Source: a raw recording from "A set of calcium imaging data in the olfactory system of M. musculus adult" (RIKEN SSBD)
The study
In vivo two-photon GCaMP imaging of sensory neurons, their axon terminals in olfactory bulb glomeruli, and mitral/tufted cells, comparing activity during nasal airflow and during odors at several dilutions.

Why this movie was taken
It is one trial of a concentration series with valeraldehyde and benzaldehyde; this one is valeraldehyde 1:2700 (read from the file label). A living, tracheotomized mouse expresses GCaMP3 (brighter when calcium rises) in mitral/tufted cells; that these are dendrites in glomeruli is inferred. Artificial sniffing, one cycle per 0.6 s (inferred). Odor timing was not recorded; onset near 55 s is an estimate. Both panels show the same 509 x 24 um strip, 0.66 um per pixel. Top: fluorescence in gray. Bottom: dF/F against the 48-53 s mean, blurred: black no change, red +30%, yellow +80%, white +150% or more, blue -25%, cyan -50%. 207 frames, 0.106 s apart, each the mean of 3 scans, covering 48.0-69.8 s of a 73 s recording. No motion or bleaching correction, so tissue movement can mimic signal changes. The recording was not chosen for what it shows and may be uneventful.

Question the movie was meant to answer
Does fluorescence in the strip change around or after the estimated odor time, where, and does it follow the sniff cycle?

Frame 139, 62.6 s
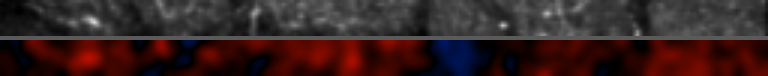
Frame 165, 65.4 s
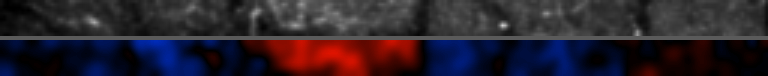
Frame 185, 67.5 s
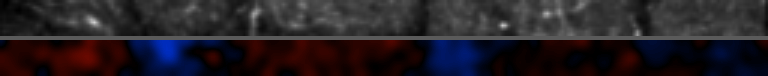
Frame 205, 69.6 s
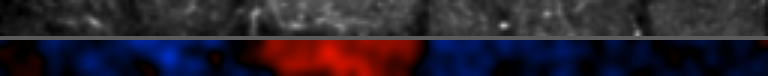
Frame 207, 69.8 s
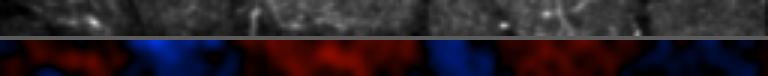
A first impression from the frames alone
After odor, the two strongest glomeruli fall below baseline and almost lose their airflow rhythm, while neighbours keep theirs. Frames: from about 63.6 s both territories stay below their pre-odor mean (roughly 7-12% by the notes) to the end. They stay dim even at 67.5 and 69.8 s, when the near end and the branching-dendrite tufts brighten. The notes put their sniff swing at about 1% or less, against 2.4% before odor. Knowledge: one sensory neuron can carry both odor and airflow signals, so adaptation by odor could also remove the mechanical drive. Inference: odor and airflow may share an adaptable step in these neurons, or local inhibition may gate both. Restriction to the strongest responders argues against global bleaching or drift, but no recovery is seen.

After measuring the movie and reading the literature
Airflow rhythm weakens in one glomerulus after odor
In all five recordings from one mouse, one smell-processing unit that had responded strongly to odor followed the airflow rhythm about three times more weakly for the last seconds of the recording than before the odor, but other strongly driven units often did not, and the cause is untested.

The tests that would settle the mechanism (sensory-terminal imaging, blank trials, clean-air pulses at set delays, receptor block) could not be run. All five movies show one strip in one mouse.

What is seen: after valeraldehyde 1:2700 the two strongest territories sit about 13-14% below their earlier level in the linearised gray panel, and their 1.67 Hz rhythm falls from 4.5 to 1.5% (G1) and 4.7 to 0.5% (G2). Near end and tufts keep theirs, the middle glomerulus gains, and the far territory, small to begin with, loses. So the reader's observation holds, but 'neighbours keep theirs' is too broad.

How general: G1 loses rhythm in 5 of 5 trials, to 0.27-0.35 of pre in equal windows. G2 does so in 2 of 5. Counting territories and trials together, 7 of 13 strong responders fall below half against 1 of 17 others, and 0 of 30 fall so far between two pre-odor windows. Means below -5% occur in 6 of 13 and 0 of 17. These entries are not independent, and 5 of the 7 losses are G1, so a special property of G1 is possible. Two strong responders gain rhythm with benzaldehyde 1:100, against a simple rule of response size.

The near end gives a single-trial comparison: rhythm kept in 4 of 4 weak-response trials, 0.68 in the one strong-response trial. Left-end motion estimates also rose in that trial, which weakens it.

Could the processing have produced it? Three-scan averaging and blurring act equally before and after, and the 0.106 s frame resolves the sniff cycle. The excerpt ends at 69.8 s, so duration and recovery are cut off. Detector offset scales percentages but not a late/pre ratio. Uncorrected axial motion remains open. Spill-over alone predicts more late rhythm than seen in 5 of 5, narrowly in two; regressing out the near end removes the loss, but also removes shared true rhythm.

Mechanism is inference. I favour reduced excitatory input (about 45%) over postsynaptic inhibition (about 30%), mainly because G1 loses rhythm without dimming in 2 of 5 trials. Neither is shown. The first reader's shared adaptable step is untested.

The nearest paper opened, PMC8059884, links suppressed mitral/tufted calcium to suppressed glutamate during odor. A weaker clean-air rhythm afterwards was not seen in the passages read. The likely source paper was not available, so absence from print is not established.

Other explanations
1. Postsynaptic afterhyperpolarisation or recurrent/lateral inhibition of mitral/tufted cells. For: fluctuations beyond the rhythm also fall to half or less in G1 in 4 of 5 trials; undershoot in 3 of 5. Against: 2 of 5 lose rhythm without undershoot, though a slow calcium tail could hide it. About 30%; not separable here from the best explanation.
2. Insensitive low end of GCaMP3. For: mean and rhythm change correlate, 0.80, non-independent. Against: G1 in benzaldehyde 1:100, ratio 0.27 at mean -0.1%. About 10%; may contribute.
3. Motion, focus, bleaching or surrounding light. For: uncorrected recording; axial motion unmeasured; G1 shares phase with the near end in the main movie; regressing out the near end leaves no consistent loss in G1 (main 1.4, 0.9 then 2.4%; benzaldehyde 1:100 2.0, 2.0 then 2.4%). Against: that regression removes any shared true airflow rhythm and over-subtracts afterwards; pure spill-over would leave more late rhythm than seen in 5 of 5 (1.7-3.8% against 0.9-1.7%), by less than 1% in two. About 10%.
4. Shared odor/airflow transduction step: a form of the best explanation; no separate test.
5. Change of airflow. Against: near end and tufts unchanged in the main movie. Below 5%; airflow itself was not recorded.

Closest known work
Nearest, opened in passages: PMC8059884, glutamate and calcium imaging of mouse mitral/tufted cells. Same: suppressed calcium with glutamate below baseline, adaptation suggested; inhalation coupling falls as concentration rises. Differs: described during odor. Left as possibly new: weaker clean-air rhythm after odor in a previously driven glomerulus.
PMC4585128 (passages): 30-s odor lowers later glomerular odor responses for minutes. Differs: odor responses, not airflow rhythm.
PMC13116878 (passages): airflow-driven sensory firing supports resting glomerular activity; no fast odor after-effect seen in the passages.
PMC5179112 (passages): inhibition can abolish respiratory activity of mitral cells in a model that mimics in vivo inhibition. Differs: input from other glomeruli.
PMC7378796 (passages), PMC6597857 (passages) and PMC8369031 (passages): sniff-locking, inhalation-linked suppression and adaptation; no post-odor rhythm loss seen in the passages.
PMC8275716 (passages): excitatory and inhibitory odor-evoked M/T calcium; not this after-effect.
PMC5960692 (passages): post-odor calcium in flies; distant.
PMC4299258 (mechanosensitivity of odorant receptors): not opened, not in the open collection.

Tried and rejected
Simple size rule: rejected; 7 of 13 strong responders lose half the rhythm, 2 of 13 gain, and 4 of 16 weak responders gain. Spearman of response with rhythm change -0.39 over 35 non-independent entries that count G1 as two halves. G2 as reliable repeat: rejected, 2 of 5. Undershoot as required partner of rhythm loss: rejected for whole G1, 3 of 5. Window-length confound: equal windows keep G1 loss in 5 of 5; chance loss between pre-odor windows 0 of 30. Pure near-end spill-over: predicts more late rhythm than seen in 5 of 5, though regression removes the effect. Lateral motion: at most 0.1 display pixel at the sniff frequency in the main movie; in benzaldehyde 1:100 the left-end estimate rises from 0.04 to 0.16, so the near-end drop in that trial is less secure. Recovery within a trial: not seen. A G1 rhythm precedes odor in 5 of 5 (2.9-4.9%), consistent with recovery between trials, but order and intervals are unknown.

